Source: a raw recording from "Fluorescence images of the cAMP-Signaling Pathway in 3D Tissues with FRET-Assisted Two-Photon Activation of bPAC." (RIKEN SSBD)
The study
The authors fuse the light-activated adenylyl cyclase bPAC to mTFP1, a two-photon antenna that passes energy to bPAC by FRET (2pabPAC), to aim cAMP production at chosen cells. PKA activity is read with the FRET sensor Booster-PKA in MDCK cysts and mouse liver.

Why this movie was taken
It is one of several recordings of control cysts lacking 2pabPAC, given the same kind of light sequence as 2pabPAC cysts. A live 3D MDCK (dog kidney) cyst is imaged by two-photon at 1040 nm; each frame is the mean of 5 central planes 2 µm apart, 0.166 µm/pixel. Left: sensor brightness. Right: smoothed acceptor/donor ratio over the baseline median, blue (0.80) through cyan, green and yellow to red (1.35 or more); higher means more PKA activity. Frames 1-5: baseline, 0-80 s; 7-26: after local two-photon stimulation of 3 cells (per file name), 148-528 s; 28-37: after whole-field one-photon light (probably blue), 593-773 s; all every 20 s. Frames 6 and 27 are black and mark pauses, when light was presumably given; exact times, doses and targets are unknown. No motion or bleaching correction, so bleaching can shift the ratio slowly.

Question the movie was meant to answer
Without 2pabPAC, does the PKA sensor ratio change after local two-photon or whole-field light, and if so where and when?

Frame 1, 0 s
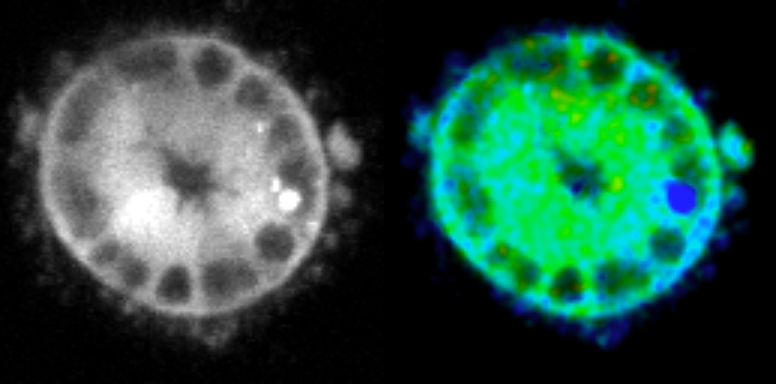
This cyst is a closed ball of MDCK kidney epithelium, a single layer of polarised cells with basal faces outward and apical faces around a central lumen. Here the lumen is a small, dim, irregular space, and the nuclei form a ring of dark ovals near the basal surface. The PKA sensor fills the cytoplasm but is largely kept out of the nuclei, consistent with the "NES" (nuclear export signal) in the file name, so the movie mainly reports cytoplasmic PKA.

Normally, adenylyl cyclases make cAMP, which frees PKA's catalytic subunits; phosphorylation of the sensor then raises its FRET ratio, while phosphodiesterases and phosphatases reverse the signal. Without 2pabPAC, these cells lack the light-driven cyclase, so the experiment asks whether light alone alters PKA activity or the readout.

At this first baseline point PKA activity looks resting, with ratios near the baseline median through most of the cytoplasm. The thin basal rim reads about 5% lower, and slightly lower again beside the bright body described below; other cysts in this dataset have the same low rim, so it is probably optical. One group of cells beside the lumen is much brighter yet has a similar ratio, probably reflecting more sensor or thicker cytoplasm rather than more PKA activity. The intensely bright, very low-ratio body among the nuclei is probably an autofluorescent or degradative deposit, or a dying cell, rather than a true PKA-low cell. Fine ratio mottling, especially over dim nuclei, is mostly noise.

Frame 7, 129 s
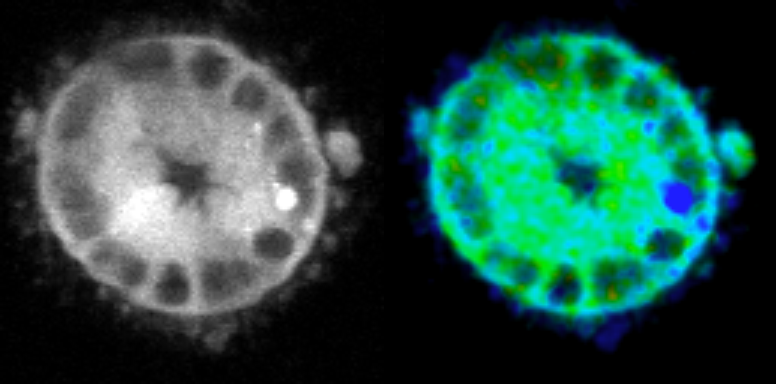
PKA activity in the cyst stays at rest through the baseline and does not rise in this first frame after the local two-photon light. No group of three cells, or any single cell, stands out with a higher ratio. That fits cells with no light-driven cyclase to make extra cAMP. In sibling cysts carrying 2pabPAC, separate patches of cells already read over 10% higher at this same point after local light, so even one early frame is informative here, though it cannot exclude a slower response.

The ratio has slipped about 1% lower across the whole epithelium, with no preferred cell. Sensor brightness has been falling steadily since the first baseline frame, so slow bleaching, slightly faster for the acceptor, is likelier than a fall in PKA activity. Within the baseline itself the ratio is too flat to show when the slip began.

The epithelium keeps its cell arrangement and narrow lumen. The low-ratio body persists while small bright granules near it shift between frames, which favours autofluorescent, probably lysosomal material over a rapidly dying cell.

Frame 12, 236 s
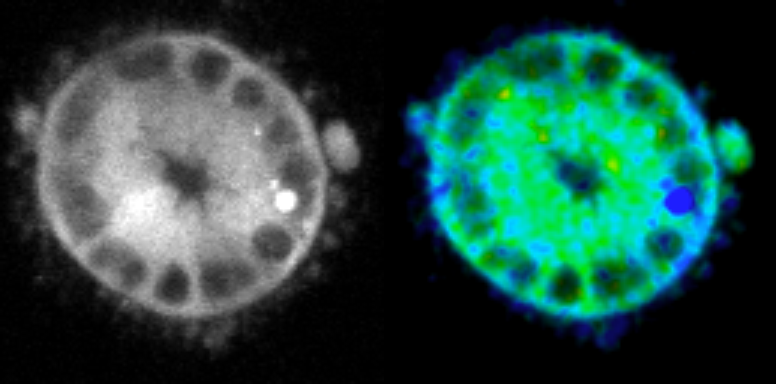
The cells keep PKA at its resting level for 100 s after the first frame following the local light, with no single cell or three-cell group raising its ratio. In sibling 2pabPAC cysts the light-activated cells were highest in the first frame and had lost more than half of that rise by this time, so a delayed response, left open earlier, is now unlikely. High-ratio specks beside the lumen and over the nuclei come and go without filling a cell; one spot beside the lumen returns at the same place but was already there at 0 s, so it is not a response to the light.

The small overall slip continues at about half a percent per minute while the sensor itself dims, still compatible with slow bleaching. The basal cytoplasm beside the low-ratio body remains the lowest part of the rim. It varies between frames but falls no more than the rest of the cyst, so nothing here suggests a local loss of PKA activity; spillover from the bright body or background mixed into a thin rim probably explains its low reading.

The nuclei, lumen and epithelial outline hold their arrangement, so the tissue shows no overt light damage.

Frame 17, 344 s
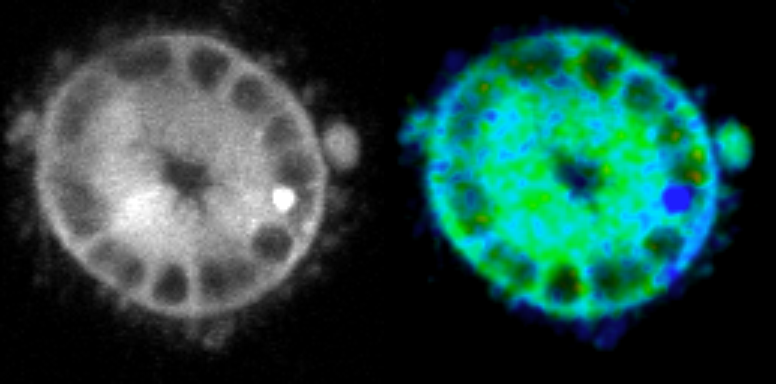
The cells still hold PKA at rest 200 s after the first frame following the local light, and no cell or three-cell group raises its cytoplasmic ratio. In sibling 2pabPAC cysts the local response has risen and almost faded by this time, so the case strengthens that the local two-photon light alone does not activate PKA here. The higher-ratio specks over the dim nuclei nearest the low-ratio body come and go and do not fill the surrounding cytoplasm, so they fit noise in a sensor-poor compartment.

The slow, cyst-wide slip continues slightly, in no preferred cell, and the sensor has now lost about a tenth of its starting brightness, as bleaching would predict. The basal strip beside the low-ratio body stays low, much as it was before the light, which does not suggest a progressing PKA inhibition.

Small granules keep appearing and disappearing around that body, whose outline changes from lobed to rounder. They are probably vesicles moving beside it or through the imaged planes. The epithelium and lumen otherwise remain intact.

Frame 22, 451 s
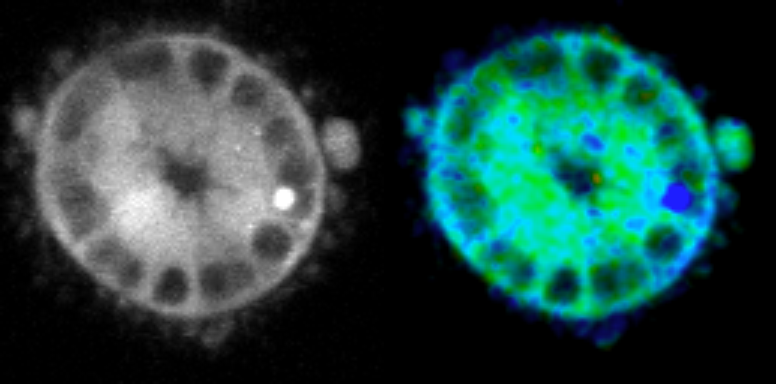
The cells still hold cytoplasmic PKA at rest five minutes after the first frame following the local light, and no cell or group of three raises its ratio. In sibling 2pabPAC cysts the local response is over by this time, so local two-photon light without 2pabPAC does not measurably activate PKA here. The high-ratio speck at the lumen edge and the strongest low-ratio specks nearby appear only in this last frame, so they fit noise. The cyst-wide slip continues at a little under half a percent per minute, compatible with bleaching, and the low basal strip beside the low-ratio body persists without spreading.

Small bright granules on the lumen side of the nuclei near that body change between frames, and a few coincide with small ratio dips. This modestly supports the idea that they and the large body contain similar autofluorescent, perhaps lysosomal, material rather than reporting low PKA. The nuclei, lumen and outline otherwise stay in place.

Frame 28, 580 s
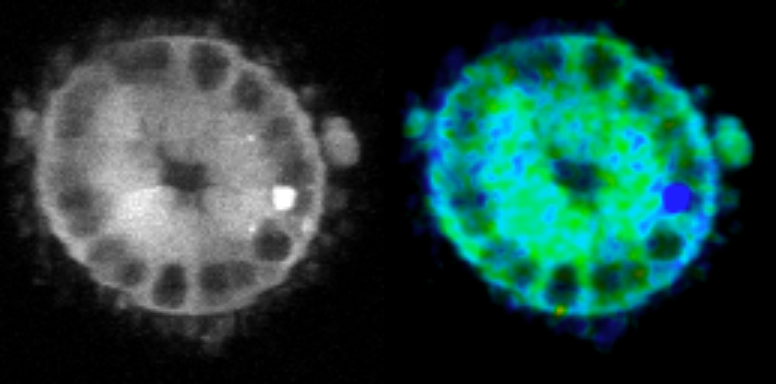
The cells still hold PKA at rest in this first frame after the whole-field light. The ratio across the cyst is within 1% of its value before the pause and remains below baseline, although this light should reach every cell. In sibling 2pabPAC cysts, the ratio has jumped across the whole epithelium by roughly a fifth at this same point. The contrast fits cells without 2pabPAC having no light-driven source of extra cAMP, and argues against a light artefact that raises the sensor ratio. A single early frame cannot exclude a slower response.

Up to the pause, the ratio had kept falling slowly with sensor brightness, as bleaching would predict. The high-ratio speck now at the basal edge is too small and isolated to be a cell's response.

The basal outline looks scalloped, as it also did in the last frame before the pause and at moments soon after the local light. The ripples repeat about every 4 µm and displace both flanks of the cyst together, so vibration during scanning explains them better than cell contraction. The nuclei keep their arrangement and the low-ratio body and neighbouring basal strip persist, so the tissue shows no clear light damage.

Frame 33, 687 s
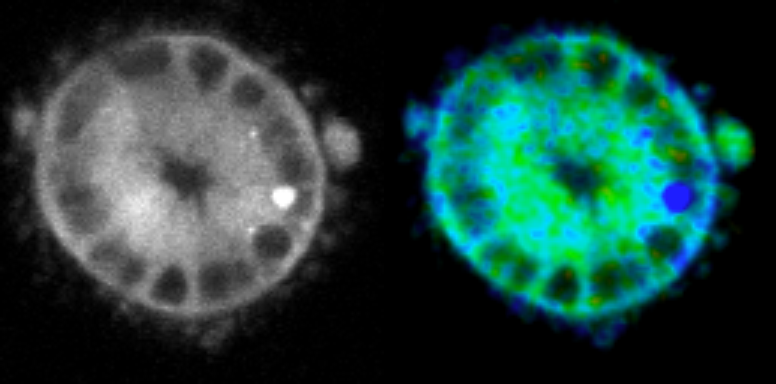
The cells keep PKA at rest for 100 s after the first frame following the whole-field light, with no cyst-wide or cell-wide rise in cytoplasmic ratio. In sibling 2pabPAC cysts the rise is immediate and still clear at this time, so the slower response left open in the last note is now unlikely. The overall ratio holds steady over this interval, a few percent below baseline. High-ratio specks over nuclei and beside the lumen keep changing between frames and fit noise.

The basal outline is most scalloped in the second frame after the light, then smooths until the cyst looks round again. The ripples keep their regular 4 µm spacing on both flanks and the cyst's mean radius stays constant within about 0.5%, so the cells are not visibly contracting; scan vibration dying down is the likeliest cause.

Near the low-ratio body, one granule brightens about 80 s after the first frame following the light, exactly where the ratio dips, again favouring autofluorescent vesicles. The nuclei and lumen stay in place.

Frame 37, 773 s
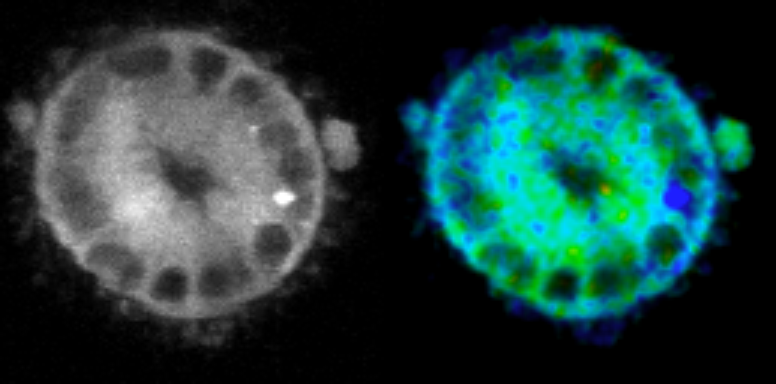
The cells hold cytoplasmic PKA at rest to the end of the recording, three minutes after the first frame following the whole-field light, and no cell raises its ratio. High-ratio specks at the lumen edge come and go within a frame and never spread into a cell, so they fit noise. The overall ratio ends slightly lower and the sensor has lost about a quarter of its starting brightness, as slow bleaching would predict.

The scalloped basal outline returns, smooths and returns again over the last three frames, while the low-ratio body flips between flattened and round in step. The ripples again run together along both flanks, so scan vibration, which can also distort the body, explains both changes better than basal contraction.

Without 2pabPAC, neither light measurably activates PKA in this cyst. Sibling cysts carrying 2pabPAC respond strongly to the same kind of light sequence with the same sensor, which supports attributing their responses to that cyclase. No drug such as forskolin, which activates the cells' own cyclases, is shown here, so this particular cyst's sensor responsiveness remains untested.

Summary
This MDCK cyst is a single layer of polarised kidney cells around a narrow lumen, carrying a largely cytoplasmic PKA sensor. Normally, adenylyl cyclases make cAMP, cAMP frees PKA's catalytic subunits, and phosphorylation of the sensor raises its ratio; phosphodiesterases and phosphatases reverse this. Without 2pabPAC, the cells lack the light-driven step.

The cells held PKA near rest through baseline (0-80 s), after the local two-photon light (148-528 s) and after the whole-field light (593-773 s). No cell or group of cells showed a sustained rise. The ratio slipped by about 4% in all while sensor brightness fell steadily by about a quarter, as bleaching would predict. Two other control cysts slipped further, by about 10%. A basal strip beside a bright, low-ratio body was low from the first frame and fell no more than the rest of the cyst. The basal outline was scalloped on and off, before as well as after the whole-field light, in ripples shared by both flanks, which points to scan vibration rather than contraction. Nuclei and lumen kept their arrangement throughout.

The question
No PKA activation is visible after either light. Frames 7-26 show no rise in any cell or three-cell group, and frames 28-37 show none across the cyst. Brief high-ratio specks over nuclei and at the lumen edge do not fill a cell, and one site at the lumen edge was already high at 0 s. The only lasting change is the slow overall slip, not tied to a light pulse. MDCK cells can also activate PKA in their neighbours by releasing prostaglandin E2 (PMC11496778), and no such spreading patch appears.

Sibling 2pabPAC cysts show what a response looks like: patches of cells standing 12-17% above the rest of the cyst in the first frame after local light, fading over minutes, then a 17-24% jump across the cyst after whole-field light. The movie therefore answers clearly for responses of that size. The target cells and doses are unknown, responses confined to the pauses would be missed, cell-sized rises of a few percent could hide in noise or bleaching, and this cyst has no positive control of its own. Each cyst is scaled to its own baseline, so the movie also cannot show whether 2pabPAC raises resting PKA, as bPAC's dark activity does in neurons (PMC8522238).

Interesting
1. One cell contains a very bright, low-ratio body, with small granules nearby that come and go; the granules on the lumen side coincide on average with a ratio dip of about 5%. Another control cyst holds a similar body. They could be autofluorescent lysosomal material, or sensor cleaved so that FRET is lost. Acid alone is a less likely cause, since the acceptor mKate2 resists low pH (PMC4207750). The body is at the limits of both displays, so its true ratio is unknown. I am moderately confident it is not a PKA readout. LysoTracker, spectral imaging and sensor-free cysts would test this.

2. The basal rim has a lower ratio than the cytoplasm nearer the lumen, already at 0 s. All four other cysts examined, with and without 2pabPAC, share a rim 3-5% low, so background mixing in a thin rim is likelier than weaker basal PKA or stronger basal phosphatase activity. Confidence is moderate. A phosphorylation-dead sensor and apical versus basal markers would test it.

3. A rounded body outside the basal surface carries sensor signal at a near-resting ratio throughout. It may be a basally extruded cell, a fragment or a neighbouring cell. Confidence in its identity is low. A membrane marker, a nuclear dye, caspase staining and longer imaging would distinguish these.

